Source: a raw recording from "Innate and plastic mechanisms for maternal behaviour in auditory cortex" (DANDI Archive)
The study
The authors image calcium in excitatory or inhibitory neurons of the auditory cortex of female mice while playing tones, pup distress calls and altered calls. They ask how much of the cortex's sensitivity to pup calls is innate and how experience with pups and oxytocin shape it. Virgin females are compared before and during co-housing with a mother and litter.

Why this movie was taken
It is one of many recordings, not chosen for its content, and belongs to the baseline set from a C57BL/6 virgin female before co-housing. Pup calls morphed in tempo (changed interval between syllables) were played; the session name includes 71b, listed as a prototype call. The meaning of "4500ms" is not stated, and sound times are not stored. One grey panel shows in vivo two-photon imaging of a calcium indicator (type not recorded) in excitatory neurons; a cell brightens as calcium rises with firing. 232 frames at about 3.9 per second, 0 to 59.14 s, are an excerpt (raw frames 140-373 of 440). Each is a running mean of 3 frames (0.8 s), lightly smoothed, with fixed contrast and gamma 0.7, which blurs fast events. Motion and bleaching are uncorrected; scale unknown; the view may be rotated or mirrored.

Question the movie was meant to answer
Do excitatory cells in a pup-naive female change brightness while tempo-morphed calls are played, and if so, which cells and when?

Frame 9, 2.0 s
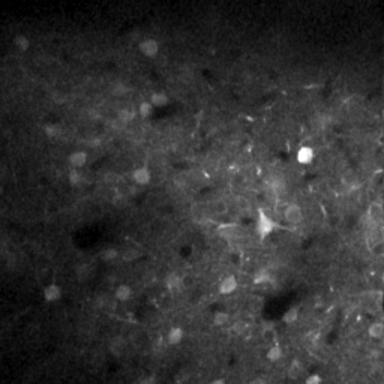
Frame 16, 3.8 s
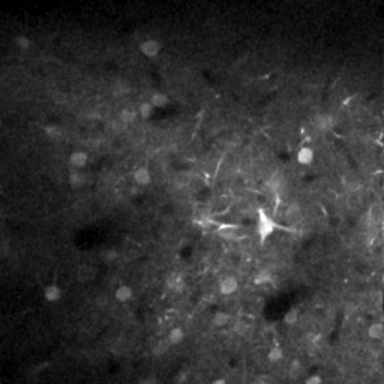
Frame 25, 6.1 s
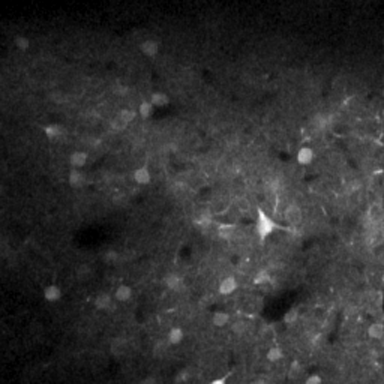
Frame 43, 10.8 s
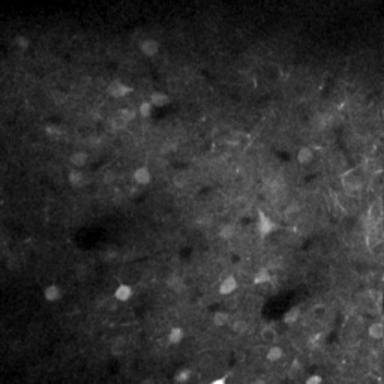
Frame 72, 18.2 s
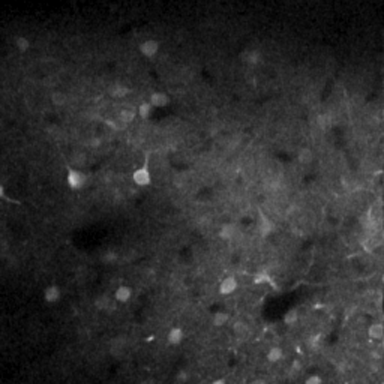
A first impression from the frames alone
The same set of neurites appears to reactivate about every 24 to 25 s, and the angular soma joins only some of the times. Seen: by eye, the same curved segment, short horizontal segment and long upright segment beside the angular cell are lit at 2.0-4.9 s, 28.7-30.2 s and 51.7-53.0 s. The small branch above the angular cell and segments beyond the compact cell, lit at 3.3-3.8 s, return at 55.0-57.3 s. The angular soma rises after the first neurites at about 2.6 s and 52.0 s but not at 28 s. In the first burst the small branch lights with the soma, while in the last it comes about 3 s later. Inference: a recurring assembly or shared axonal input with variable recruitment of the local soma. The spacing may be chance, a repeated sound or a slow network rhythm. Caution: depth shifts near 3 and 27 s may expose the same layer, and some of these segments are faintly visible again during or just after the 48 s shift.

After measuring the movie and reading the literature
Neurites relight together sometimes, not on a clock
The same thin nerve-cell branches do light up again in a mouse's auditory cortex, but as several separate units that fire together only sometimes, and a second recording of the same spot shows no sign of the suggested 24-25 second spacing.

Two needed tests could not be run: sound times and a depth stack are missing. The cause of the events is therefore untested, and depth change is only indirectly excluded.

Fine branches beside an angular cell in a pup-naive mouse's auditory cortex were said to reactivate as a set every 24-25 s, the cell joining only sometimes. Recurrence is real. After registration, the same segments light near 3-5, 28-30 and 52-54 s. The soma rises in the first and last bursts and mainly decays through the middle one.

The 'set' comes apart. I sorted 14 segments into seven units, five containing several segments. A second baseline recording shows the same field, and there 9 of 9 within-unit pairs (r 0.80-0.97) exceed all 82 between-unit pairs (at most 0.47). The ranking survives thinning past the running mean, and nearness does not explain it. Such values match branches of one neuron in print, so I infer that each multi-segment unit is one cell's process cut by the focal plane.

The three bursts recruit 7, 4 and 6 of 7 units; only four units join all three. Other events recruit two. Starts within the middle burst differ by up to 2.3 s, which speaks against a layer coming into focus. Against my reading, reference somata and a dark vessel also brighten in the first and last bursts, more than the neuropil does; only the middle burst has mostly steady references. The 48 s flash begins just before the largest movement, within the blur of averaging.

The clock is not supported. Three bursts give two intervals. The 24.8 s peak is nominally unusual here (p=0.045, after the fact) but absent in the second recording (p=0.77), and neuropil shows nothing there.

Do units coincide beyond chance? In the first movie yes (p=0.0002), but segments were chosen from those bursts. In the second, rises coincide (p=0.005 for seven units, 0.022 for four), while whole traces do not clearly (variance p=0.10-0.17, peak p=0.02-0.07). Windows there recruit one to five of seven units, and the soma joins at 50 s but not at 58 s.

So variable participation repeats in one of one matching movies, in one field of one mouse. The drive may be sound, movement or spontaneous activity; motion results are mixed. The record mentions none of this and the paper could not be opened. Synchronous branches, recurring ensembles and variable recruitment are known. I judge this an ordinary example.

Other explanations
Depth shift exposing one layer: about 0.08 for the main bursts, about 0.25 for the 48 s flash. A proper test needs a z-stack, which does not exist here. For: reference structures are not steady in bursts 1 and 3. Five somata boxes rise 4-34% at 2-5 s and 16-41% at 52-54 s, and a dark vessel 23% and 17%, more than neuropil (10%, 9%); a second dark box rises 27% at 28-30 s. C/E and soma rises follow motion in 701 (p<0.001 uncorrected). Against: at 28-30 s five of five somata and one of two dark boxes change 4% or less; no unit follows motion in 705 (all p>0.07); units start up to 2.3 s apart in burst 2; at 48 s C and E are already rising at 47.6 s, before the 1.2 px shift at 48.1 s, though three-frame averaging limits that order.

True 24-25 s rhythm: about 0.03. For: 705 block-shuffle p=0.045. Against: two intervals, 2 of 7-unit extra events, 701 p=0.77, neuropil p=0.47-0.49 at that period.

Repeated sound as a contributor: about 0.25, untestable without the log. 705 neuropil has power near 12 s (p=0.04, global p=0.65), not 701 (p=0.17-0.54).

Movement or arousal as contributor: about 0.3; only brain motion available, result mixed.

One shared axon for all segments: about 0.02; contradicted by separate timetables.

Noise or display artefact: below 0.01; same pixels in two recordings.

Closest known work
Nearest: PMC6974354 (opened passages): branches of one layer 5 neuron in visual cortex correlate at r=0.92, branch-specific events rare. Same: tightly correlated fragments. Differs: sparse labelling and traced neurons, visual cortex; here identity is inferred.
PMC6821494 (opened passages): in motor cortex most dendritic transients coincide with global events and L2/3 branches almost never act alone. Same: segments of a unit act together. Differs: arbor and soma imaged together.
PMC8376248 (opened passages): groups of visual cortex neurons coactivate repeatedly, judged by circular shifts. Same idea; differs in somata and far more data.
PMC12685297 (opened passages): repeats of one sound in auditory cortex recruit differing neurons. Same: variable recruitment; differs in known stimuli.
PMC6737089 (abstract only): population cascades in auditory cortex; somata and statistics differ.
PMC5614559 (opening only): thalamic axons in auditory cortex; segments here were not typed.
Left as new: only one field's example of variable recruitment seen in neurites, without a named cause.

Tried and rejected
Stable-pixel principal component as depth index: discarded, it tracks the soma (r=-0.79). A 12 s neuropil rhythm looked shared after running-mean detrending, which favours such periods; with linear detrending and autoregressive surrogates it failed (global p 0.65, 0.79). Trial timing guessed from recording lengths gave no consistent phase. Periods of 5.1 and 10 s in two other mice had p near 0.01 uncorrected, global p 0.17 and 0.26. In my first draft I called the 701 synchrony weak from level traces; rise-based synchrony is significant there, so both results are given.

Processing: the three-frame mean blurs onsets to about 0.26 s either way and raises correlations; thinning lowers within-unit r to 0.70-0.89 (705) and 0.56-0.90 (701) but keeps the ranking. The excerpt (about half of the raw frames) limits 705 to three bursts and cannot show a period. Single-plane imaging cuts arbors into fragments and can hide somata. Clipping affects the soma's height.

